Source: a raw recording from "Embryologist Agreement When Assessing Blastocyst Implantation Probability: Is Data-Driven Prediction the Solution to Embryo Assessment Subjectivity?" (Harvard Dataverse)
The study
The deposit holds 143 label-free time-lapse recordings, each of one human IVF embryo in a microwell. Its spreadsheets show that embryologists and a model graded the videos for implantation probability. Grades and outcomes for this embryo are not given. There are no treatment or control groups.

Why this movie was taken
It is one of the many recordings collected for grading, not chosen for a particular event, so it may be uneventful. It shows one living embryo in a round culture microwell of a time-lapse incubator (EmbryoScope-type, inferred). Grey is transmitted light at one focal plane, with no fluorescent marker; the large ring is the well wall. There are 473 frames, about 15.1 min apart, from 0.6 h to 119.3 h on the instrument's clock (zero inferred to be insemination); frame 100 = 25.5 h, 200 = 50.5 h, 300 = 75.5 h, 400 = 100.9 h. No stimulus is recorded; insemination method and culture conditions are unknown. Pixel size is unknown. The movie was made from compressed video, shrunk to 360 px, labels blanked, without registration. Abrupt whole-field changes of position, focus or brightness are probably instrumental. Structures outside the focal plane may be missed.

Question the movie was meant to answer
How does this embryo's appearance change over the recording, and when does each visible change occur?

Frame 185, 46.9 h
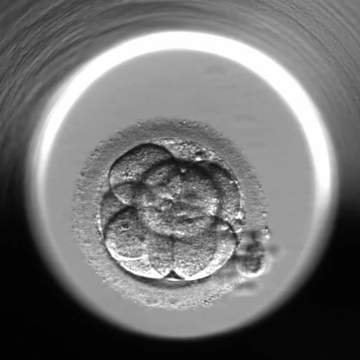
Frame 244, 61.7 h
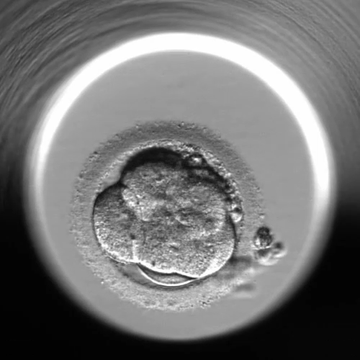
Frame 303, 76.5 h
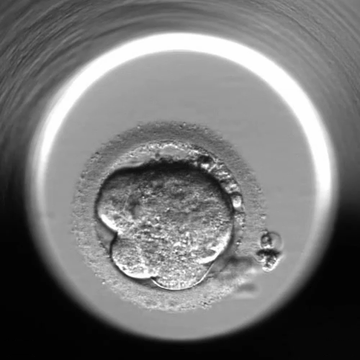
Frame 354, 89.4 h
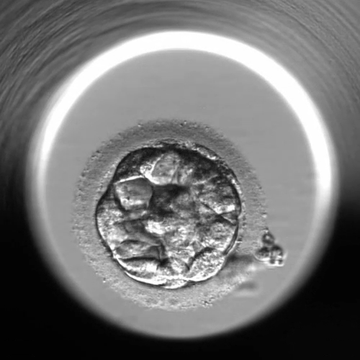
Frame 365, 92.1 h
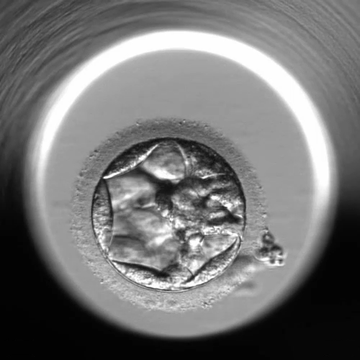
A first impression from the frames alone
Early compaction fully reverses before division, then re-forms quickly. Seen: blastomere contacts broaden and most internal boundaries fade by 61.7 h. Boundaries return by about 65 h, the cells stand rounded around open gaps near 66.7-68.2 h, and by 75 h most have merged into a smooth mass. Known: mitotic rounding stiffens the cortex and weakens adhesion, and human embryos usually compact on day 4. Inference: adhesion is already competent at about eight cells but too weak to survive a near-synchronous mitotic round, so the first and second compactions may differ in junction maturity. The whole embryo loosens, rather than single dividing cells, which suggests either strong synchrony or a shared drop in contractility.

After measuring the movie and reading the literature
Early embryo compaction loosens around division, then re-forms
In one human embryo the cells partly press together about two and a half days into culture, come apart around a round of division, and then pack together more tightly, a behaviour already reported in more than half of human IVF morulae; why they come apart was not tested.

The cause of the loosening could not be tested: there is one focal plane and no marker of mitosis, adhesion or tension. What is seen is a sequence, fully measured in 1 of 4 embryos.

After the third cleavage the cells are distinct, with a sharp notch at the bottom (50-56 h). Contacts broaden and internal boundaries are weakest at about 61 h. The outline stays lobed, so this compaction is partial. The contrast dip is shallow but deeper than any other run at 49-60 h in 21 of 21 settings; gaps between cells fall from 2.6% to 0.1% of the core and reopen to 1.6%, in 20 of 21 settings. Boundaries return from 62-63 h and bottom contacts open at 64.5-64.7 h. Clear daughters appear from about 67 h, many by 68-69 h. By 76-80 h contrast is about 41% below its peak.

Focus, drift and repeated frames do not explain this. Projection in a single plane could contribute to the first fading: HCUI_76 shows an 11% contrast dip with no compaction seen. Compression and resizing would not open and close gaps in this order (inference).

The first reader's "whole embryo loosens" is not supported at onset. At frame 256 the bottom again resembles its state before compaction (0.74 v 0.47), but the top still resembles the compacted state (0.36 v 0.61) and the embryo as a whole is level. Local onset fits individual cells rounding for mitosis, the best reading at about 60%. Against it, bottom contacts reopen 2-2.5 h before visible daughters, and published decompaction is mostly not tied to division. RYBC_852 shows rounding before daughters at a later time, by eye only; its measurements do not show a first compaction. BDQW_578 and HCUI_76 show no full cycle. Two embryos cannot separate division from other causes, nor show that synchrony or junction maturity matters.

The phenomenon is known. PMC9883889 scored decompaction with re-compaction in 168 of 281 human morulae and called its causes unclear; its text and table disagree on whether the 28.5% tied to division is of 168 or of 281. Mouse blastomeres bulge out of the compacted embryo in mitosis (PMC2781390). The dataset record does not mention compaction; the source paper could not be read. What is left is the order of loosening and furrowing cell by cell, which needs the full focal stack.

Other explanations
1) Loosening not driven by mitosis: a fall in adhesion or contractility that happens shortly before division. About 28%. For: 2-2.5 h lead; old bottom contacts re-exposed (0.74 v 0.47); PMC9883889. Against: overlap with the division round in both embryos that showed it; the top does not loosen with the bottom at 256, which speaks against a drop shared by all cells.
2) Mostly optical: overlying or rotating cells hide boundaries at 58-62 h. About 10%. For: single plane, shallow dip, an 11% dip without compaction in HCUI_76, shifting cells. Against: contacts flatten progressively, notch smoothed, gaps close and reopen in 20 of 21 settings, zona sharpness unchanged.
3) Focus, drift or brightness step: about 2%; a check speaks against.

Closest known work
Nearest: PMC9883889 (opened in passages): human time-lapse; decompaction defined as independent blastomeres seen after an earlier compaction, then re-compaction; 168 of 281 morulae (59.8%), 82.2% with one episode. Its text gives 28.5% of the 168 as associated with division; its Table 4 counts (42+19+14+5=80) make 28.5% of all 281, which would be 47.6% of 168. Same: the phenomenon, species and method. Differs: I saw no frame-by-frame timing of loosening against furrows in the passages read. Left as new: only the cell-by-cell order of loosening and furrowing, which one plane does not settle.
PMC2781390 (opened in passages): mouse 8- to 16-cell blastomeres round and bulge from the compacted embryo in mitosis, mean bulge index 72%. Differs: mouse, per cell.
PMC7571684 (opened): human fourth-division order and ICM fate; no mention of compaction.
PMC7618924 (opened in passages): human blastocyst mitosis 51-53 min; timing only.

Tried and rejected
Laplacian spread and fine gradient do not separate the first compaction well. Boundary contrast is not specific: HCUI_76 dips 11% without compaction. Gap fraction is uninformative in RYBC_852. The idea that the whole embryo reopens at once was tested by patch and failed. Exact cell counts were not attempted because cells overlap in one plane. Searches for human compaction-onset and compaction-mechanics papers did not return the specialist works expected.

